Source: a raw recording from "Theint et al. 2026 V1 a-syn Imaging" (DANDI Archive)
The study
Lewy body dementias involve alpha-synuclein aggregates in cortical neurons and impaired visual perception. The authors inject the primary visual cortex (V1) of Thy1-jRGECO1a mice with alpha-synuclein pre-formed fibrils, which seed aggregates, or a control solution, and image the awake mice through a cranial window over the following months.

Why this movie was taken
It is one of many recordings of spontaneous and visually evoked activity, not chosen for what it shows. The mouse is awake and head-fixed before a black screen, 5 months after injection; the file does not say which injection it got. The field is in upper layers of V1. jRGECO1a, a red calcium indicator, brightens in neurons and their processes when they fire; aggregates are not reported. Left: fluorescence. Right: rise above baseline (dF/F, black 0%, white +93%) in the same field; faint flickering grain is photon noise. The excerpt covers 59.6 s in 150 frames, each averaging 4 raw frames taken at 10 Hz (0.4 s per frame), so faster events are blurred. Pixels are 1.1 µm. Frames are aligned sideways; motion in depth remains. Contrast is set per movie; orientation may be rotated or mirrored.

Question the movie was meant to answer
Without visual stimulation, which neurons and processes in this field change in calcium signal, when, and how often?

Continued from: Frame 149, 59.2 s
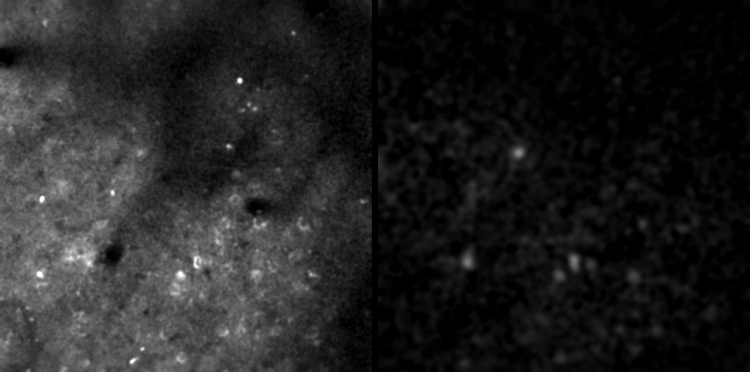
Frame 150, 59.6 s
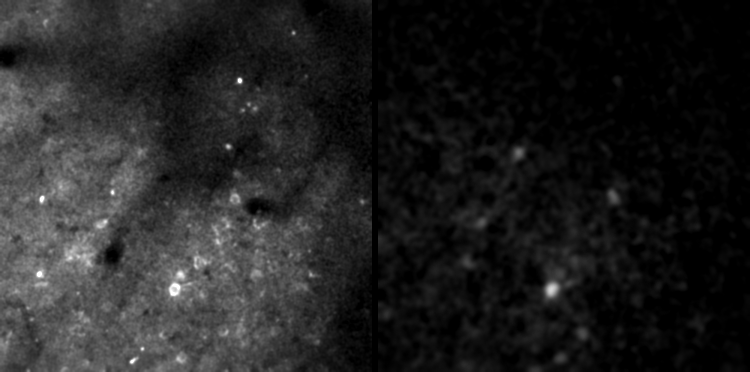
One neuron below the central vessel fires strongly and almost alone, while the few sources raised at 59.2 s mostly fade. It goes from near baseline to the brightest cell in the field within 0.4 s, probably through a short burst of spikes. The same cell took part in the 10.8 s burst. Its bright rim and dark centre fit calcium-bound indicator in the cytoplasm around a nucleus that largely excludes it. A faint, short process beside it is probably a dendrite carrying back-propagating spikes. Haze rises only slightly, so input to this cell may be selective rather than broadly shared.

The elongated cell loses nearly all its rise within this frame, which fits a brief burst followed by rapid clearance. The cell beside the smaller vessel also dims, whereas the opposite-side source falls only slightly, consistent with continued firing. Weaker rises beside the central vessel, near the smaller vessel and low in the patch may be new firing, but they are small and the movie ends before they can be confirmed.

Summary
Upper-layer V1 neurons fire when their dendrites receive enough input; calcium enters with the spikes, jRGECO1a brightens, and the signal fades as calcium is cleared. With the screen black, small, changing groups fired on a background of mostly quiet cells. Early flashes at 0.4, 2.0 and 2.8 s and strong single-cell bursts at 4.0 and 5.2 s gave way to co-activations at 10.8, 12.0 and 16.8 s. The broadest came at 22.0–22.4 s, when eight or more cells rose and two kept bursting until about 23 s. Others followed at 26.8, 39.2, 44.0 and 58.4 s, with lulls such as 9.6 and 48.8–49.6 s between them. One neuron flared almost alone at 59.6 s. After its peak a typical flash kept about 60% of its rise 0.4 s later and 25% after 0.8 s. This is slower than the 0.15 s half-decay reported in anaesthetized mice carrying this transgene (PMC6181368), so many cells probably kept firing briefly. Shared input, perhaps tied to arousal, may have driven the groups, but nothing recorded here shows it; in darkness, running barely changes excitatory cells in V1 (PMC5030095). Haze often rose with the cells. Vessels and resting puncta stayed sharp and in place, so tissue motion explains little of it, and most lulls are probably real.

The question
The movie answers this well for the larger signals. Some 60 to 90 cell-body-sized sources rose clearly, most densely below the central vessel, usually for one to three frames. About half did so once and half in two or more separate episodes; the busiest, a ringed cell low in the patch, rose ten times in the minute. The 16.4 s neuron returned in at least five later episodes, and two opposite-side neighbours were active in turn or together at 34.4–40.8 s. One neuron at the field's edge stayed bright from about 33 to 42 s. Processes brightened beside active cells at 10.8, 37.2, 46.4 and 59.6 s, but few could be assigned securely. Groups recurred every few seconds, without clear periodicity. Spike rates remain unmeasured because each frame averages 0.4 s, and small depth movements cannot be fully excluded.

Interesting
1. Two separated neurons below the central vessel rose together at 22–23, 26.8, 39.2, 44.0 and 58.4 s. Their signals correlate at 0.84 over the minute, against at most 0.32 when one is shifted in time, and still 0.70 without the largest event. They probably belong to one recurring ensemble. Confidence is moderate, since the pair was picked after the fact. Test with longer recordings, other sessions of this field and paired patch-clamp.

2. Co-activation and haze separate: at 16.8 and 26.8 s at least five neurons rose with a field-wide haze of only 1–2%, whereas at 12.4–12.8 s haze reached 7–8% with almost no active cells. Neuropil signals in mouse V1 are coherent over at least 200 µm (PMC5519560), so broad input may arrive without making these cells fire. Blood-volume changes are an alternative. Confidence is moderate. Test with a static second fluorophore and pupil and running records.

3. The edge neuron held its calcium high for about nine seconds, while most flashes lasted about one. It may fire tonically or handle calcium poorly; the movie cannot link this to any injected material. Confidence that it is not displacement is high, that it is tonic firing low. Test with a shifted field of view, later sessions and post-mortem staining.

Bright resting puncta persist without calcium-like flashes and could be lysosomal jRGECO1a, which accumulates in these lines (PMC6181368).

